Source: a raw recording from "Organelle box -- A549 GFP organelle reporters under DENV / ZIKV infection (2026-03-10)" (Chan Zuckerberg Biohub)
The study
Live human A549 lung adenocarcinoma cells, each well carrying one GFP-tagged organelle marker, were imaged in two uninfected wells, a Dengue-infected well and a Zika-infected well.

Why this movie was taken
It is one of 15 ACTB fields from Zika well D3, part of a systematic collection comparing organelle markers across conditions; it was not chosen for what it shows. Left: GFP-tagged ACTB, a marker for the actin cytoskeleton, as a maximum projection that may not span the cells' whole depth. Right: the same field in label-free phase, one plane, reconstructed from brightfield. Spinning-disk confocal, 0.353 µm per pixel. There are only four frames, at 0, 6, 12 and 18 h after the first; filming began an unspecified few hours after virus was added, at a dose not given. No channel reports which cells are infected. Cells can move, divide or detach unseen between frames. GFP is reduced in size and shown at gamma 0.7 with fixed contrast; the brightest parts can saturate. There is no correction for bleaching, drift or focus. Fields of one well may overlap and are not independent replicates.

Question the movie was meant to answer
Do GFP-ACTB signal and distribution, cell shape or cell number change over 18 h in a Zika-exposed well, and does any change differ from uninfected and Dengue wells?

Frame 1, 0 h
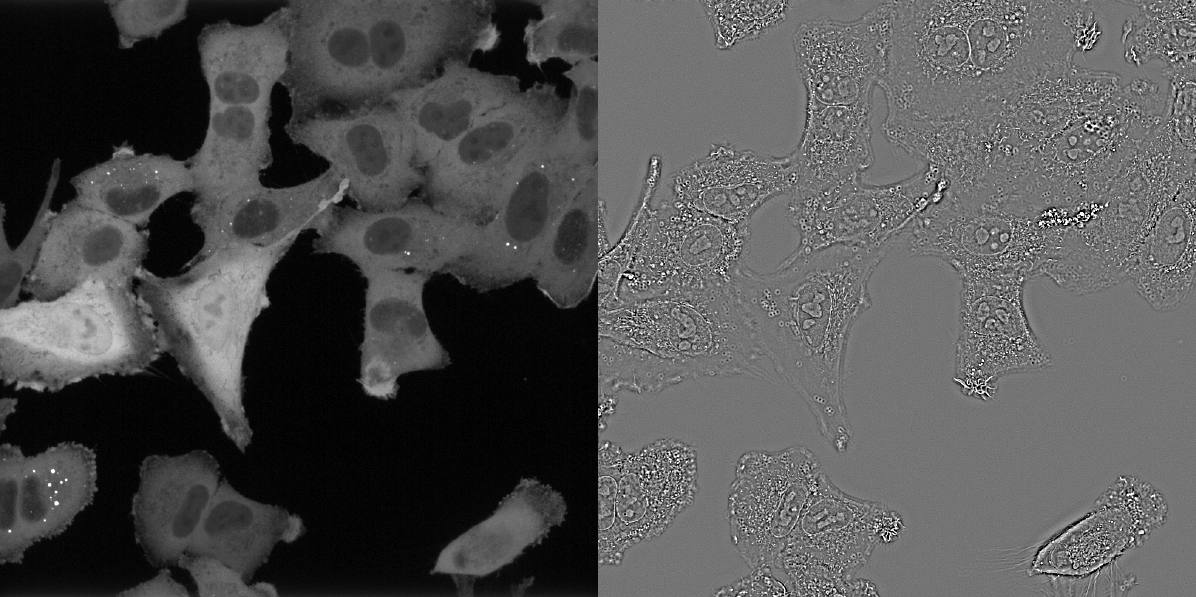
These are A549 lung adenocarcinoma cells, epithelial cells that grow in loose islands and crawl into open space. Their β-actin cycles between soluble monomer and filaments, which push out the leading edge, brace the cortex and pull in the rear. Zika virus builds its replication sites on ER membranes and, in other work, reorganises the cytoskeleton around them; the experiment asks whether actin, shape or cell number changes as infection proceeds.

At this first time point the cells are spread, attached and apparently motile. GFP-ACTB is mostly diffuse in the cytoplasm, probably a large unpolymerised pool, with enrichment at ruffled, spiky free edges and few obvious stress fibres. An isolated cell looks polarised, with a ruffled end opposite thin fibres, probably retraction fibres, still attached to the substrate. Most nuclei are dark, as expected if the fusion is largely kept out, but two neighbouring cells are far brighter and their nuclei nearly match the cytoplasm, sparing only nucleoli. High expression, or GFP cleaved from actin, could explain this; so could altered nuclear transport. Bright puncta in a few cells may be aggregates or actin-rich vesicles. Paired nuclei suggest binucleate cells or recent divisions. None of these features identifies infection, and filming began after virus addition, so this is not an uninfected baseline.

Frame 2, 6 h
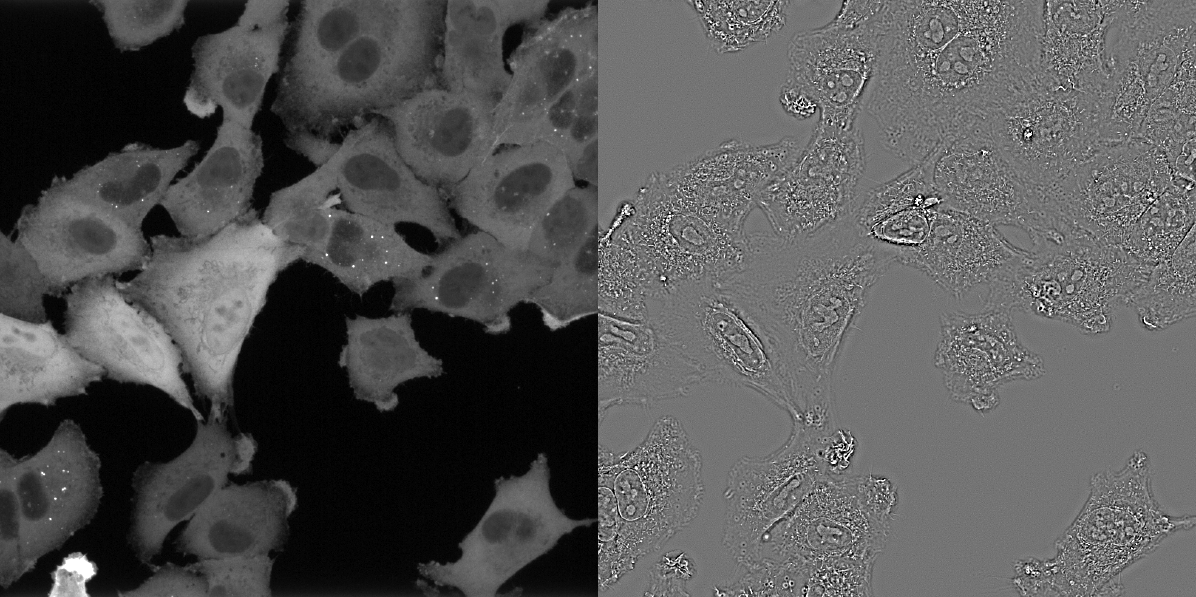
The cells are still remodelling their actin and migrating, with no obvious wave of rounding or loss. One cell has separated from the central island and now sits alone, more compact, with ruffles at several edges. The lone polarised cell has spread into a shape with several protrusions, so its single front-rear axis has not lasted, probably because protrusion sites have shifted. The stacked pair at the top now narrows at a clear boundary, so these look like two cells rather than one binucleate cell.

In the left group three strongly expressing cells now sit where two were visible; division of the left one could explain this, but so could entry from outside the field. A separate, still brighter, compact and ruffled cell has appeared at the lower edge, and it must have come from outside or brightened since 0 h. The three in the group retain nuclear GFP slightly above cytoplasmic levels, which favours a stable expression trait or free GFP; a bright cell in an uninfected well shows much the same balance, so this is not a sign of Zika. Dark threads in their cytoplasm are probably mitochondria excluding soluble GFP-ACTB. Puncta persist in several cells, as they do in uninfected A549 cells, which also migrate and divide.

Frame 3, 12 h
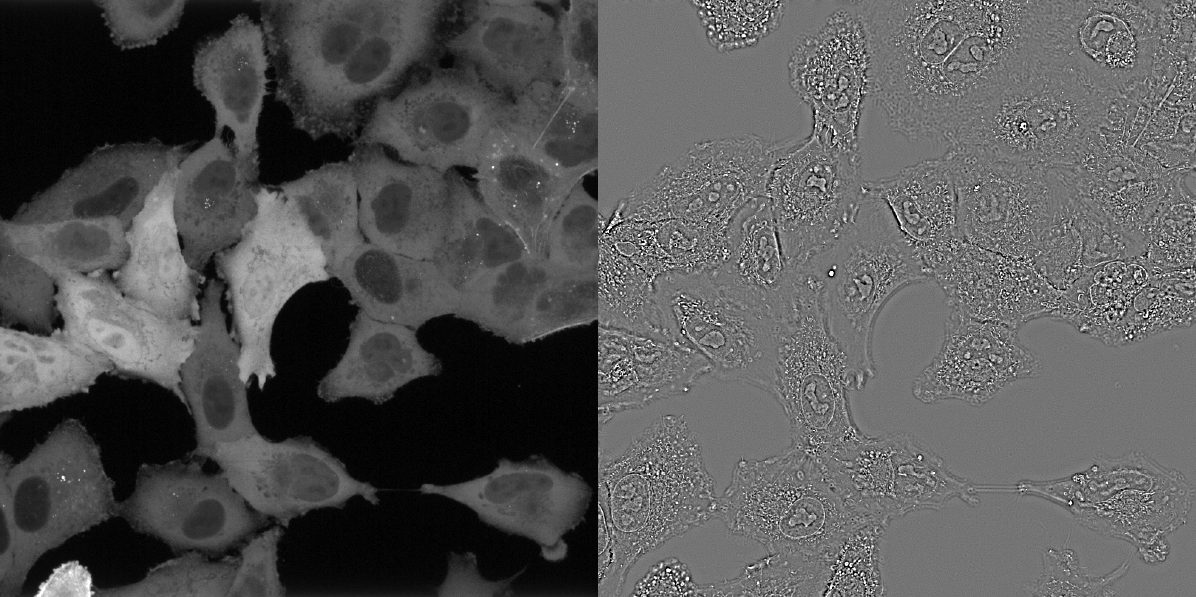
Several ordinary cells now carry a zone pressed against the nucleus that excludes GFP-ACTB. It is clearest in both cells joined by a thin strand and in the binucleate top cell, where the signal falls to roughly 55–70% of the nearby cytoplasm; in one strand-joined cell the nucleus curves around it. The zones look granular in phase, without nucleoli, so they are cytoplasm packed with something that displaces soluble actin. Zika gathers ER into large perinuclear replication compartments [PMC10754076], on one side of the nucleus in A549 cells [PMC13288479], so these are plausible candidates; crowded Golgi, ER or lysosomes would look similar, and nothing here labels virus.

The cells still migrate and remake contacts, without widespread rounding or loss. The compact cell that had left the island touches it again. The largest strong expressor has lost its lower contact and ends in finger-like processes, beside a dimmer cell that has pushed up. Where one lone cell stood, the two strand-joined cells have similar brightness; they may be daughters on a late intercellular bridge, but mitosis was not captured, and a retraction fibre or tether would look similar.

A fourth strong expressor is present in the left group, by division or entry. One of the four now has a nucleus about a third brighter than its cytoplasm.

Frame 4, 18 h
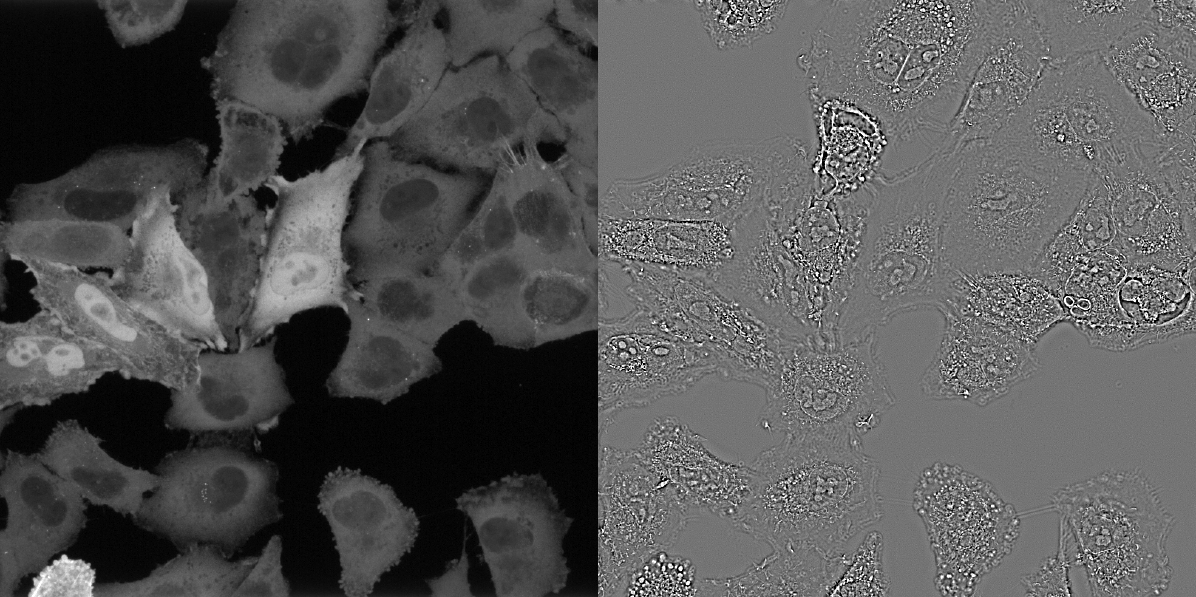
Internal reorganisation has advanced while most cells stay spread. In the binucleate top cell the GFP-poor zone is now sharply bounded, about 15 by 10 µm, with a small brighter core; its signal is about 59% of nearby cytoplasm, against 68% at 12 h. In a cell below the strong expressors the nucleus is kidney-shaped. Two cells, one below the top cell and one in the right island, have sharp inner phase outlines around smooth pockets that lack GFP-ACTB, beside or around a nucleus that is still recognisable. That argues against mitotic rounding, which spreads GFP evenly through the cell, and favours vacuolation or retraction from damage. Zika can cause ER-derived vacuoles before death [PMC6971992], but neither cell is shown to be infected.

All four nuclei of the left group of strong expressors now outshine their cytoplasm. In the two leftmost the ratio is 1.75–1.9, and this is mainly cytoplasmic loss: nuclear signal is nearly unchanged while cytoplasm has fallen by about a third and looks fibrous. Thinning, organelle crowding or incorporation into filaments could contribute. In the other two the shift is small, near 1.35. Dimmer neighbours keep dark nuclei, so a general imaging change is unlikely.

The dim cell between them has become compact, and the left cell of the tethered pair appears to have left its cluster and moved closer to its partner, faint strands still between them.

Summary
A549 cells crawl by cycling β-actin between monomer and filaments, which push out fronts, tension the cortex and retract rears, while contacts hold the cells in loose islands. At 0 h the cells were spread, with mostly diffuse GFP-ACTB, ruffled free edges and mostly dark nuclei. By 6 h one cell had left the central island and a lone polarised cell had formed several protrusions. By 12 h the first had rejoined, and a strand joined two cells where the second had been. By 18 h those cells lay closer together, still joined by faint strands.

Meanwhile several cells developed a zone beside the nucleus that excludes GFP-ACTB, clear at 12 h and sharper in the top cell at 18 h. At 18 h two cells held smooth GFP-free pockets, more like vacuolation or damage than mitosis. Strong expressors in the left group numbered two, three, then four, through division or entry. All four nuclei outshone their cytoplasm at 18 h, strongly in two that had lost about a third of their cytoplasmic signal.

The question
This movie answers partly. GFP-ACTB distribution changed: exclusion zones appeared beside nuclei, and cytoplasmic signal fell in two strong expressors. Overall signal fell about 14% (median over cell area), but three uninfected fields fell 9–13%, so this slight dimming is not evidence of infection. Individual shapes changed in every interval without field-wide rounding or actin collapse. Cell-covered area rose from about 51% to 65%, as it also rose in the uninfected fields, so net loss is not apparent; exchange across the edges prevents a firm count. Lobed nuclear shadows and exclusion zones also appeared in another Zika field and a Dengue field and were less evident in the three uninfected ones, but this was judged by eye, a crude outline measure did not separate the conditions cleanly, and few fields were compared. Without an infection marker no change can be assigned to Zika.

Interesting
1. In the binucleate top cell the exclusion zone was not distinct at 0 h, faint at 6 h (about 80% of cytoplasmic signal), then 68% and 59% at 12 and 18 h. It is probably a crowded membrane compartment, possibly the perinuclear ER cluster where flaviviruses replicate [PMC10754076; PMC13288479]. Staining double-stranded RNA, viral NS3, ER and Golgi in the same cells, in all wells, would test this.

2. The two cells with GFP-free pockets resemble one in another Zika field. ER-derived vacuolation before paraptosis-like death is known for Zika [PMC6971992], but ordinary damage is possible. An ER-lumen marker, a membrane-integrity dye and frequent imaging would decide.

3. In two strong expressors the cytoplasm lost GFP while the nucleus kept it. A bright cell in an uninfected well also had nuclear signal close to cytoplasmic, so only the later cytoplasmic drop needs explaining. I am confident of the shift, not its cause. Blot sorted bright cells for free GFP, and measure cell thickness and endogenous actin.

